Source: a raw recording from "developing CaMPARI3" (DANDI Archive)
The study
CaMPARI is a fluorescent calcium sensor that violet light converts permanently from green to red while calcium is high. Its fluorescence also dims reversibly on binding calcium, so it can follow activity live, with the opposite sign to GCaMP. The authors expressed CaMPARI1 and candidate variants in mice with viral vectors and compared them by two-photon imaging of visual cortex.

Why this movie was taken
It is one of many recordings made for that comparison. It shows CaMPARI3 (variant 15, local AAV injection) in a living mouse (P60), about 100 µm deep by the recording's name, with 950 nm excitation, during visual stimulation of unrecorded type and timing. Left: fluorescence, fixed contrast. Right: same area, fall below each pixel's 85th percentile in this clip, in noise units; dimming is white. Raw rate 30 Hz; 12 raw frames averaged per movie frame (0.4 s), 150 frames, 0 to 59.6 s, smoothed in time and space. It is a 172x172 px crop of a 512x512 field, enlarged 2-fold; crop and excerpt were chosen using the authors' traces, not at random. No scale; orientation may be rotated or mirrored. Motion and bleaching are uncorrected; flickering mottle is noise, and movement, stray light or vessel shadows can also appear.

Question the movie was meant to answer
Does the sensor's fluorescence change during the recording, and if so where, when and for how long?

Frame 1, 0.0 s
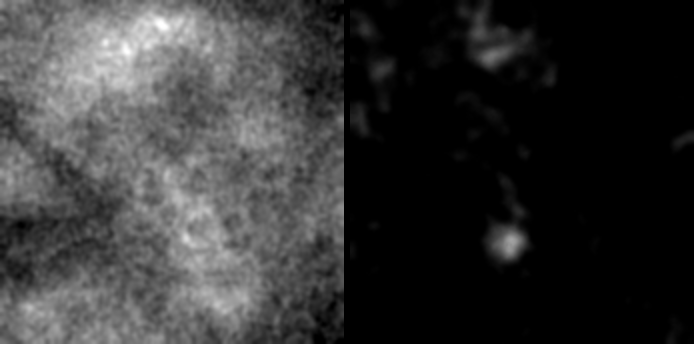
The tissue is superficial visual cortex of a living mouse, about 100 µm down, where neuron cell bodies probably sit in a dense neuropil of dendrites and axons. When such neurons fire, voltage-gated channels admit calcium, which pumps and exchangers then clear over roughly a second or longer. CaMPARI3 in the cytosol dims reversibly as it binds that calcium, so an active cell should darken and then recover. The recording asks which cells do this while the animal is shown visual stimuli of unknown timing.

The sensor fills the neuropil diffusely, and a faint ring suggests a cell body whose nucleus holds less sensor. The dark, branching bands at one side are probably blood vessels or their shadows.

One compact, soma-sized body beside that ring is already below its own high level for this clip, so the neuron probably starts with raised calcium. A thin strand of weaker dimming leads away from it, perhaps a dendrite sharing the signal. The body hardly stands out from the neuropil in raw fluorescence. Patchier dimming near the brightest neuropil could be local activity or tissue movement. A single frame cannot separate a calcium rise from drift in baseline; recovery of fluorescence would support calcium.

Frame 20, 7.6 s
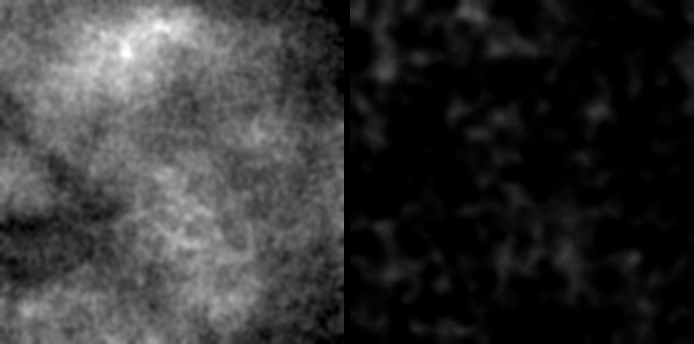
The neuron that began the clip dimmed has probably cleared most of a calcium load. Its compact dimming is still strong at 1.2 s, has shrunk to faint remnants by 2.4 s and no longer stands out as a soma by about 5 s. Regained fluorescence is what CaMPARI3 should show as pumps and exchangers lower cytosolic calcium and the sensor releases it, so recovery supports activity over slow baseline drift. The onset came before the clip, so the transient's full length is unknown. The thin strand faded too, which fits a dendrite sharing the signal but does not prove it.

From about 5 s, weak, shifting dimming spreads across much of the neuropil without settling on any cell body. Low-level activity in many fine processes could produce this, but so could noise or a small overall brightness change. The patch by the brightest neuropil weakens without clearing fully, and slight tissue movement remains possible there.

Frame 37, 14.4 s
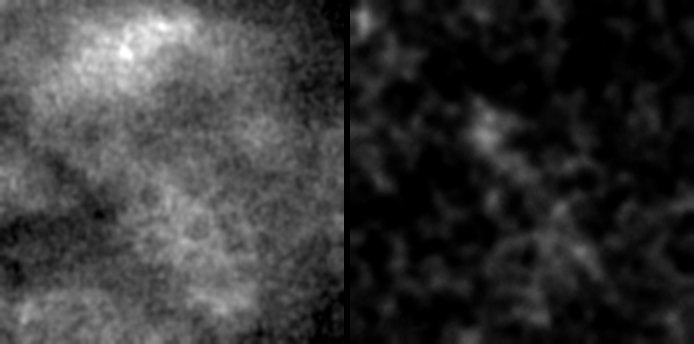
A neuron's soma probably takes up calcium in a burst of firing here, then clears it more slowly. The compact, round body is absent at 7.6 s, strongly dimmed by 8.8 s and at its peak by 9.2 s, about a tenth below its surroundings. It is already weaker by 10.0 s, shrinks by 11.2 s and leaves an uneven remnant at 12.0 to 13.2 s that merges into diffuse dimming by 14.4 s. Onset within about 1.2 s and decay over several seconds fit channel-driven entry followed by pumping and release from CaMPARI3, perhaps prolonged by repeated spikes. CaMPARI1 is slow and CaMPARI2 releases calcium faster (PMC6202339); the rate of this variant is not given. The field dims by only about 2% near 8.8 s, so a shared brightness change is an unlikely cause. Without stimulus timing, a visual response cannot be told from spontaneous firing.

From 12.0 s, weaker dimming builds in a separate patch and, by 14.4 s, extends along branching, oblique strands. Active dendrites or axons could produce this, but the whole field loses nearly 3% of its brightness at the same time, so a shared change is equally plausible.

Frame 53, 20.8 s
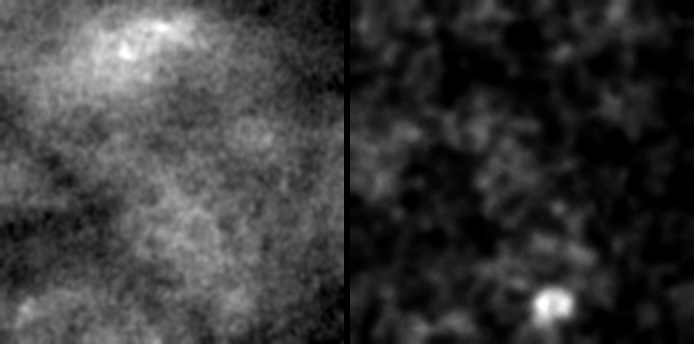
The neuron that fired near 9 s has probably just fired again, filling its cell body with calcium faster than pumps and exchangers can remove it. The dimming returns to the same soma about 12 s after the first onset. It is not distinct at 19.6 s, forms a ring by 20.4 s, as expected of cytosol around a nucleus with less sensor, and fills the body by 20.8 s. The onset therefore takes at most about 1.2 s, and this dimming is already stronger than the first. The sensor there also looks weaker in raw fluorescence, as expected when CaMPARI3 binds calcium. Surrounding neuropil dims far less, which argues against a field-wide brightness change. Recovery has not yet been seen, so duration is unknown, and without stimulus timing so is the trigger.

Before this, no soma is active, but the neuropil is not fully quiet. The patch left at 14.4 s largely fades by about 16 s, then weak dimming returns around and above this soma, broadest at 17 to 18.4 s, and narrows to an arched band that persists to 20.8 s. Prolonged activity in processes or part of another cell could produce it, as could a small shift of the tissue.

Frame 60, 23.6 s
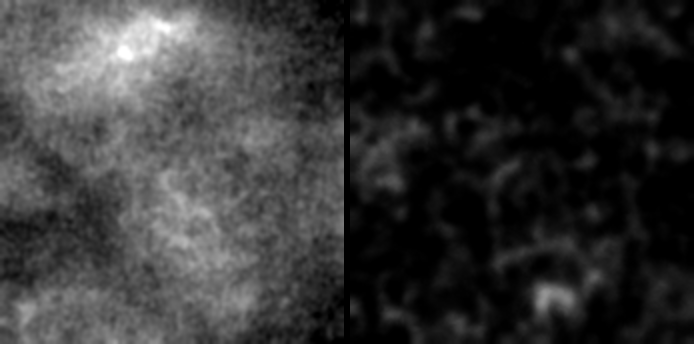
The neuron probably keeps gaining calcium briefly, then clears most of the load. Its soma dims further after 20.8 s, is most strongly dimmed at 21.2 to 21.6 s, and is already recovering by 22.4 s. A weak, uneven crescent remains at 23.6 s, so the transient has lasted more than 3 s so far. This rapid rise and slower return repeats the same cell's transient near 9 s, only stronger, which suggests more spikes or a shorter gap between them. It again fits spike-driven entry followed by pumping and calcium release from CaMPARI3. The crescent may be cytosol around a nucleus with less sensor, though uneven recovery or movement could also shape it. A short strand below the soma dims and fades with it, perhaps a dendrite sharing the calcium.

Elsewhere, diffuse dimming declines while thin curved lines stand out above the soma. The neuropil around them becomes no crisper in raw fluorescence, so a focal shift is not shown; fine processes holding some calcium, slight sideways movement or noise could each draw such lines.

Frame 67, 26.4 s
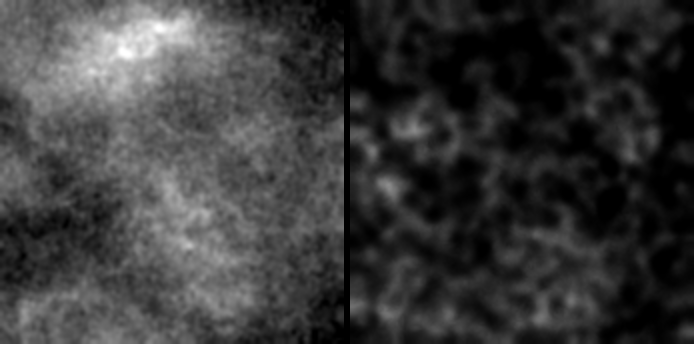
The neuron finishes clearing its calcium load. Its crescent of dimming persists through 24.0 s, weakens by 24.4 s, is barely visible at 24.8 s and is no longer distinct at 25.6 s. From an onset around 20 s, the transient lasted about 5 s, much like the same cell's first one, with a tail much slower than its rise. This fits rapid entry followed by pumping and release from CaMPARI3, though the movie cannot say which of those limits the recovery.

The tissue is quietest at 24.4 to 24.8 s. From 25.6 s, weak dimming spreads as a net through most of the neuropil and strengthens to 26.4 s without filling any soma, while the whole field loses about 2.5% of its brightness. The detail in the neuropil does not blur in step, so lost focus is a poor explanation. A shared change fits better, such as blood volume altering how much light passes, which dims even calcium-insensitive GFP in mouse visual cortex (PMC12119086). Diffuse neuropil calcium could contribute too.

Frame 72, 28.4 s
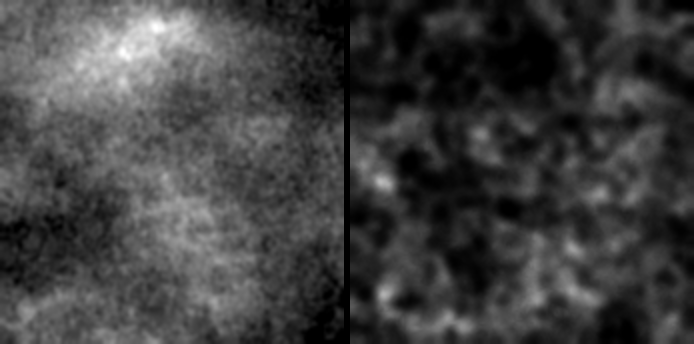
No neuron fires strongly enough here to dim its whole soma, and the cell that cleared its load by about 25.6 s stays quiet. Weak dimming instead keeps reorganising in the neuropil. A short strand stands out from 26.8 s, narrows to a spot by 27.2 to 27.6 s and fades as neighbouring spots and branching patches appear at 28.0 to 28.4 s. Local calcium in dendrites or axons could do this, but the tissue also shifts sideways slightly over these seconds, and a faint ring seen in raw fluorescence at 26.4 to 27.2 s softens by 28.0 s. Small movement may therefore shape some of the fine pattern.

A small spot beside the probable vessel strengthens from about 27.6 s and persists to 28.4 s, so it is unlikely to be pure noise. It is smaller than the earlier somata, so it could be an active process or a displaced vessel edge. By 28.4 s dimming is broader and the whole field is darker, and this slow, shared build-up lacks the abrupt, soma-confined onset of the earlier transients.

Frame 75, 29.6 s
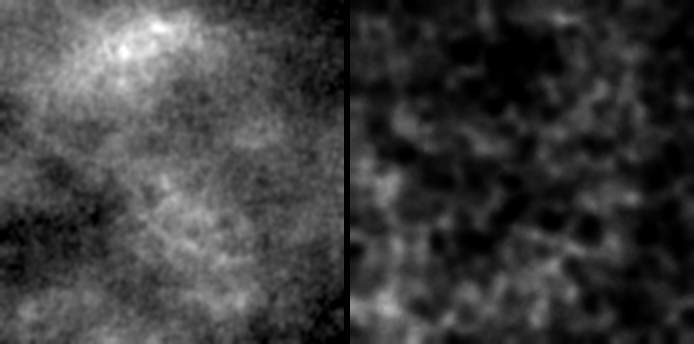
The tissue returns toward its quieter state without any neuron producing a clear soma-wide calcium transient. Weak neuropil dimming is broadest at about 28.8 s, then falls through 29.2 to 29.6 s, most clearly on the side away from the probable vessels. Calcium clearing from many fine processes could restore the sensor's fluorescence this way. However, fine strands and the brightest neuropil spots sharpen in raw fluorescence as the dimming declines, so tissue returning toward an earlier focal position probably contributes.

One patch briefly forms an uneven ring at 28.8 s, then fills in and weakens by 29.6 s. Calcium in cytosol around a nucleus could look like this, but the patch is faint, has no abrupt onset and fades with its surroundings, so I would not count it as a cell firing. The small spot beside the probable vessel persists but becomes broader and weaker, which still does not separate an active process from a displaced vessel edge.

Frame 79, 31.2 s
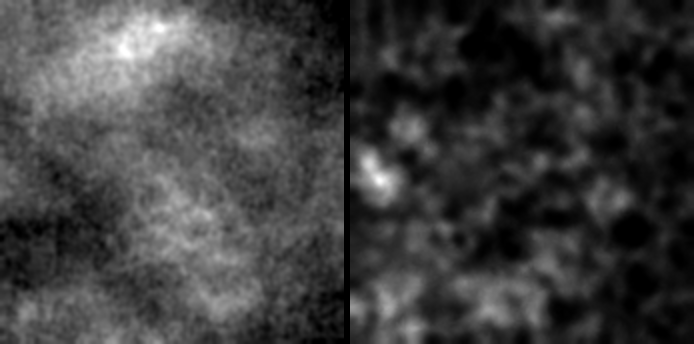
A neuron or a thick process beside the probable vessel is probably taking up calcium. Dimming there is weak and diffuse at 29.6 to 30.0 s, becomes distinct by 30.4 s, and strengthens through 30.8 s to its highest level so far at 31.2 s. A rise over about 1.2 s, confined to one compact, two-lobed body, resembles the onset of the earlier transients and fits spike-driven calcium entry that CaMPARI3 reports by dimming. The uneven shape could be cytosol partly surrounding a nucleus, or a dendrite leaving a soma.

The case is weaker than for the earlier cells. Below its surroundings the body is only about 4 to 5% darker, roughly half or less of the earlier somata, and part of its apparent strength comes from the whole field darkening again by 31.2 s. The site also lies near a vessel edge, where slight movement could mimic activity, although fine detail is not clearly lost as it dims. Recovery is not yet visible; a return of fluorescence over seconds, without matching change at the vessel, would favour calcium.

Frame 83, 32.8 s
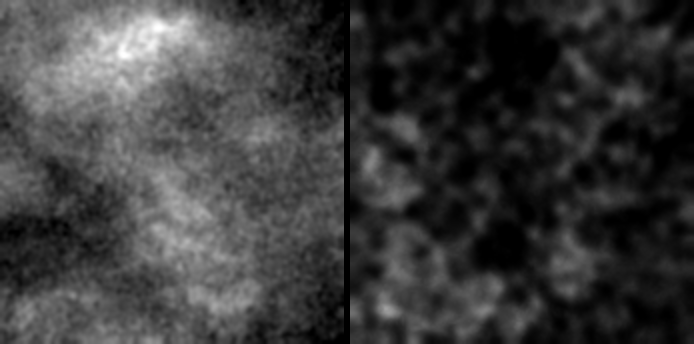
The compact body beside the probable vessel is probably clearing its calcium load. Its dimming holds near its peak through 31.6 s, weakens at 32.0 s and is mostly gone by 32.8 s, about 2.4 s after it became distinct. Compared with its surroundings, the body has then recovered almost fully. Rise, brief plateau and return of fluorescence fit calcium entry followed by pumping and release from CaMPARI3, and favour a transient over steady drift.

The remaining weak patch, which reaches the dark vessel branch, belongs to dimming shared with the rest of the field, because the vessel's own shadow stays darkened after the body recovers. The ring in raw fluorescence becomes fainter rather than clearer by 32.8 s, so a return to focus does not explain the recovery. Slight movement of the vessel edge is still possible, and the event is smaller and shorter than the soma transients.

No other cell shows an abrupt soma-wide transient. The broad neuropil patches farther along the vessel side weaken and rearrange, without revealing whether they reflect activity in fine processes or a shared brightness change.

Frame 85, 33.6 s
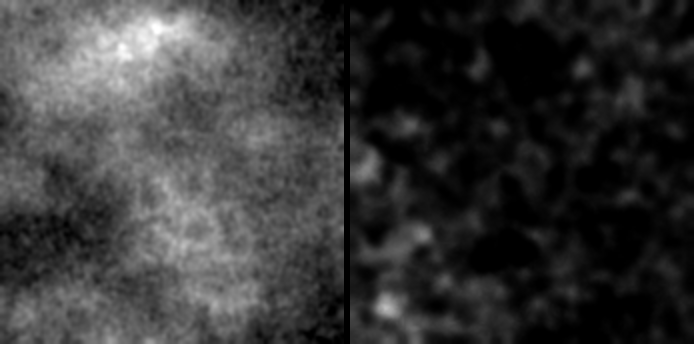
The tissue settles towards rest, with calcium probably low in most neurons and fine processes. Weak dimming falls across nearly all the neuropil from 32.8 to 33.6 s, including the broad patches along the vessel side. Calcium clearance would return CaMPARI3 to its brighter state, but the probable vessel's shadow brightens slightly as well, so part of the change is probably a shared gain in light. The faint ring, probably cytosol around a nucleus, also becomes clearer in raw fluorescence by 33.6 s, so a small focal change may accompany it.

Next to that ring, a soma-sized area stays free of dimming and widens slightly. It is the cell body that was dimmed when the clip began, and it is brighter than its surroundings now, so that neuron is not reporting raised calcium.

Only a few small sites stay dimmed. One spot below the probable vessel sharpens and persists, perhaps an active process. A short strand along the dark vessel branch emerges from the earlier patch, where a displaced vessel edge is at least as likely. No soma-wide transient begins.

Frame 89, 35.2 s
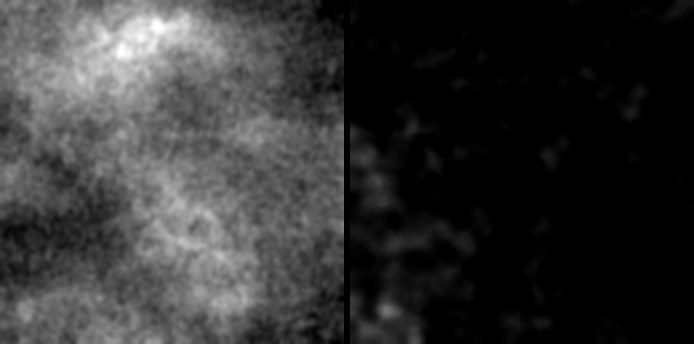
Neurons and fine processes across most of the tissue show no sign of raised calcium, and no soma-wide transient begins. Weak dimming falls steadily from 33.6 s and is nearly gone by 35.2 s on the side away from the probable vessels, so the sensor there is close to its own high level. Overall brightness rises by nearly 3%, and the shadow of the probable vessel, which should hold little neuronal sensor, brightens too. A shared change in light, for instance as blood volume falls, therefore explains this better than calcium clearance alone. The ring around the likely nucleus also sharpens in raw fluorescence, so a small focal change is possible, but the fine strands do not sharpen with it.

The small spot below the vessel behaves differently. Its dimming strengthens through 34.0 to 34.4 s while its surroundings quieten, then weakens at 34.8 s and is faint by 35.2 s. A process loading and clearing calcium could do this. However, a neighbouring bright spot becomes clearer in raw fluorescence, so a small structure shifting sideways remains plausible.

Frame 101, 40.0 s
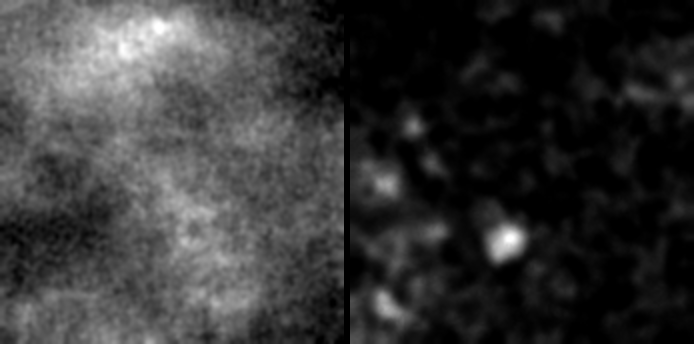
The neuron that was dimmed when the clip began probably fires another burst of spikes, loading its cell body beside the faint ring with calcium again. The soma is quiet through 37.6 s and shows a weak arc of dimming at 38.4 s. By 39.2 s it is a strongly dimmed, uneven body, and by 40.0 s it is fuller and rounder. Relative to its surroundings it is darkest at 39.6 s, by about a tenth, so the rise takes about 1.6 s; the later strengthening partly reflects the whole field growing darker. Such a rise within one soma fits channel-driven entry outpacing clearance. The early arc may be cytosol around a nucleus, although noise can shape so faint a signal. Nearby neuropil dims far less, so a field-wide brightness change cannot explain it. Recovery is only beginning, if at all.

Weak dimming in the wider neuropil returns at 36.0 to 36.8 s, then subsides before this onset. Patches along the vessel side, including the recurring spot below it, strengthen by 40.0 s as raw strands soften slightly. Movement may contribute there, though active processes remain possible.

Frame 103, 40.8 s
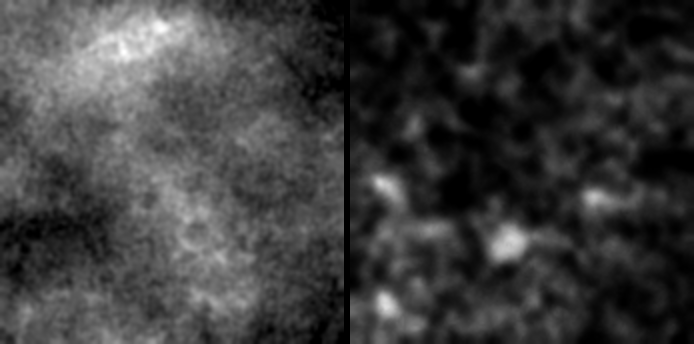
The firing neuron has passed its calcium peak and is clearing its load. Its soma is most strongly dimmed at about 40.0 s, slightly less at 40.4 s, and by 40.8 s has lost its intense centre while keeping its outline. The whole field darkens by about 2% over the same 0.8 s, which hides part of the recovery: relative to its surroundings, the soma has already regained about 40% of its lost fluorescence since 39.6 s. Pumping therefore probably outpaces entry, at a speed that release from CaMPARI3 may also limit. A faint strand appears beside the soma, perhaps a dendrite sharing the calcium, but comparable weak dimming is growing elsewhere.

On the far side of the ring, a small elongated site emerges at 40.4 s and strengthens by 40.8 s to about 5% below its surroundings, trailing a weak tail. It is smaller than the active soma, so an active dendrite is possible. It grows as weak dimming spreads through the neuropil, but it darkens more than the field does, so the shared change alone does not explain it; slight movement could.

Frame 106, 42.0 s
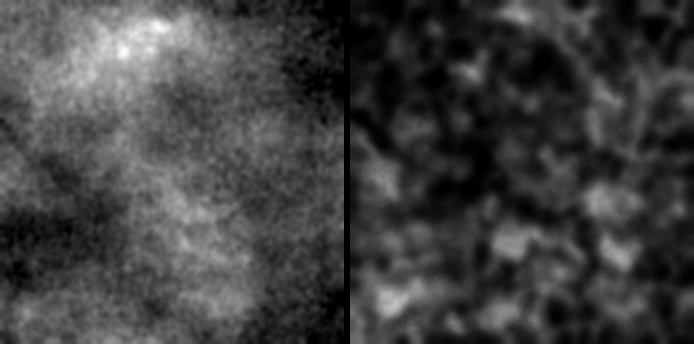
The active neuron keeps clearing its calcium load. Its soma weakens steadily from 40.8 to 42.0 s but keeps most of its outline, about 3.6 s after the first arc of dimming. Much of what remains is the whole field growing darker; relative to its surroundings the soma has regained about two thirds of its lost fluorescence. This fits gradual pumping and calcium release from CaMPARI3. The curved strand beside it becomes clearer as the soma fades. Thin dendrites usually clear calcium faster than somata, so this weakens the idea that the strand is simply sharing the soma's load.

Beyond the ring, the elongated site broadens into a weaker, soma-sized patch, while a second compact site emerges at 41.2 s and strengthens through 42.0 s to about 5% below its surroundings. Another neuron or dendrite may be loading calcium there. However, weak dimming spreads across the neuropil and the vessel shadow alike, thin lines appear, and the ring and fine strands blur in raw fluorescence. A shared brightness change and a small focal shift therefore probably both contribute, and may exaggerate these sites and prolong the soma's apparent recovery.

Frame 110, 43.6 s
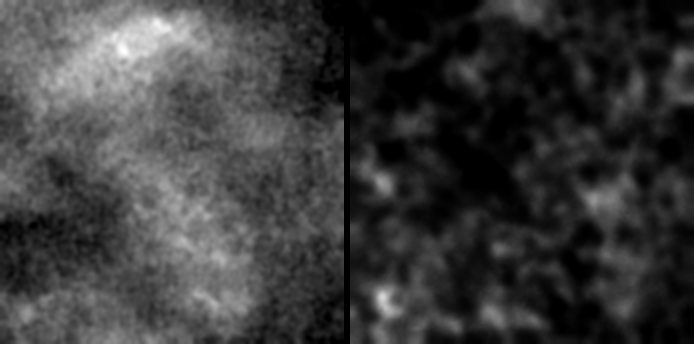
The active neuron has probably cleared nearly all of its calcium load. Its soma changes little through 42.4 s, fades from 42.8 s, and leaves only a small, uneven remnant at 43.6 s, about 5 s after the first arc of dimming. The curved strand beside it fades over the same interval. A rise within about 1.6 s and a slower return again fit spike-driven entry followed by pumping and calcium release from CaMPARI3.

Beyond the ring, the soma-sized patch regains a small intense core, strongest near 42.8 s, then weakens; the second compact site fades from 42.8 s to a faint trace. Both exceed the dimming of their surroundings by about 5 to 6% at their strongest, so brief calcium loads in other cells or dendrites are possible. However, the whole field is darkest at 42.4 s and regains about 2% by 43.6 s. That shared brightening, rather than a return to focus, hastens all these recoveries, since fine raw strands stay soft throughout.

The recurring spot below the vessel instead contracts and stays strongly dimmed while its surroundings quieten, as around 34 s. An active process or a shifted structure remains possible.

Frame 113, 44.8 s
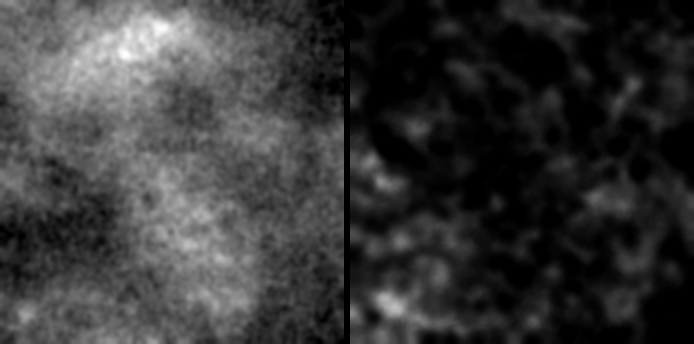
The tissue settles towards low calcium, and no neuron starts a new soma-wide transient. Weak dimming falls through most of the neuropil, fastest from 43.6 to 44.4 s, and the small remnants near the ring drop to the level of the mottle. CaMPARI3 releasing calcium would do this, as would a shared gain in brightness. The ring becomes clearer in raw fluorescence only at 44.8 s, after most of this brightening, so a return to focus did not cause it. A soma-sized patch on the side away from the vessels fades more slowly and stays weakly dimmed; this could be the tail of a calcium load or an uneven baseline.

Around the probable vessel the trend reverses. Faint patches build within and just below the dark branch from 44.4 s, while the recurring spot broadens rather than clearing. Dimming inside the vessel's shadow is unlikely to be neuronal calcium. A shifted edge or slight widening of the vessel, which would absorb more light, fits better and weakens the active-process reading of that spot.

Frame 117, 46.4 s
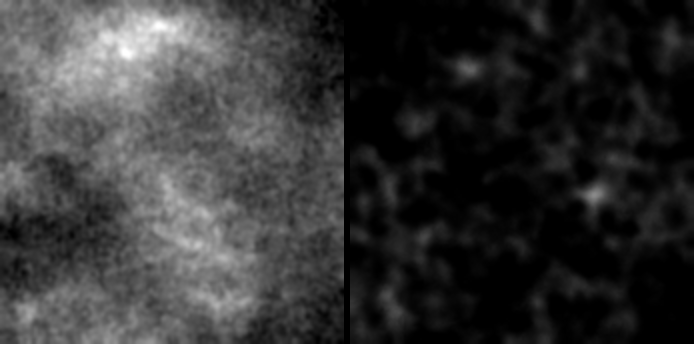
The tissue around the probable vessel returns towards its brighter baseline, and no neuron starts a soma-wide calcium transient. Dimming within and below the dark branch, including the recurring spot, falls together, fastest after 45.2 s, and is faint by 46.4 s. Such shared recovery, with the vessel's own shadow brightening, fits a vessel narrowing or shifting back better than calcium clearing separately from several processes, though this cannot be excluded at the spot. Fine strands and the ring are crispest at 45.2 to 45.6 s and soften again by 46.4 s, so focus does not follow the recovery.

On the side away from the vessels, the soma-sized patch largely breaks up by 45.6 s, then a much smaller site emerges within it at 46.0 s and strengthens at 46.4 s, with faint arms. It reaches about 5% below its surroundings, so a dendrite or part of a cell may be loading calcium there. Another small site, just below the brightest neuropil, strengthens gradually from 45.6 s, where slight movement of the neighbouring bright spots is equally plausible. Whether either grows to fill a soma, then recovers, would help decide.

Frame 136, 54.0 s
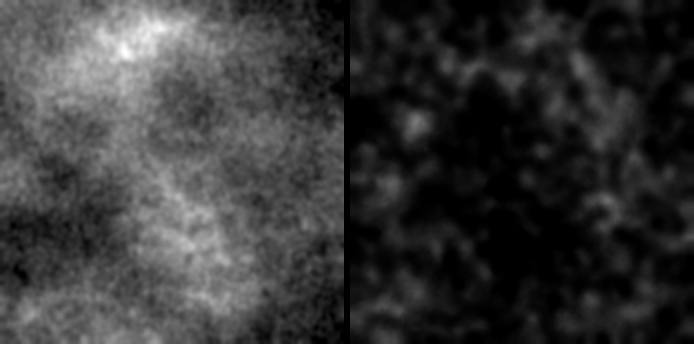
The neuron that fired near 39 s may load a little calcium again. A small, weak dimming sits within its soma from about 49.6 s, is strongest at 50.8 to 51.6 s at about 5% below its surroundings, half its earlier depth, and is gone by 52.8 s. The field is near its brightest then, so a shared darkening cannot explain it. Yet it covers only part of the soma and builds more gradually than it recovers, unlike the earlier transients, so a few spikes or a small displacement are both plausible.

Elsewhere no neuron dims its whole soma, and the tissue reaches its quietest state of the clip near 51.6 s. The two small sites that were growing at 46.4 s fade by 47.6 s, so neither became a soma-wide calcium load. A weak, roughly soma-sized patch away from the vessels gathers by 48.8 s and breaks up by 50.4 s, too faint to count as firing.

Weak dimming then returns, forming a branched band away from the vessels by 54.0 s. A persistently faint site above the probable vessel also strengthens, perhaps a process, but the whole field darkens by about 3%, so movement or a shared brightness change is equally plausible.

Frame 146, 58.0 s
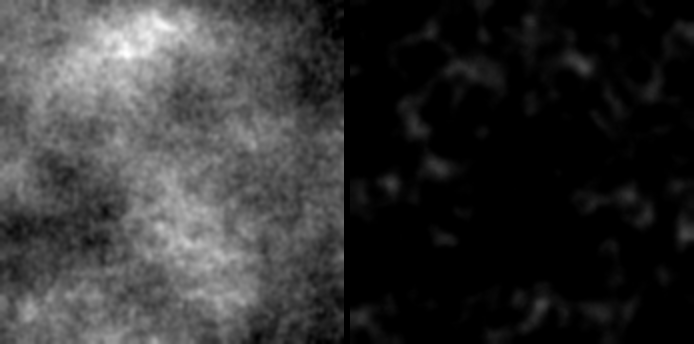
No neuron starts a soma-wide calcium transient, and most cells and processes show no sign of raised calcium by 58.0 s. The branched band away from the vessels breaks into patches by 54.8 s and is largely gone by 56.0 s. Weak dimming then returns over much of the neuropil, including a curved strand that forms at 56.8 to 57.2 s and is almost gone by 58.0 s. A dendrite could hold calcium that briefly, but the strand rises and falls with its surroundings, so movement or a shared brightness change is at least as likely.

The ring around the probable nucleus is clearest at 56.0 to 57.2 s, with no matching dimming, so that cell's cytosol is probably low in calcium. At 58.0 s the ring is blurred, yet the tissue is nearly free of dimming. Focus does change, then, but the spread of weak dimming does not follow it; a shared change in brightness or diffuse neuropil calcium fits better.

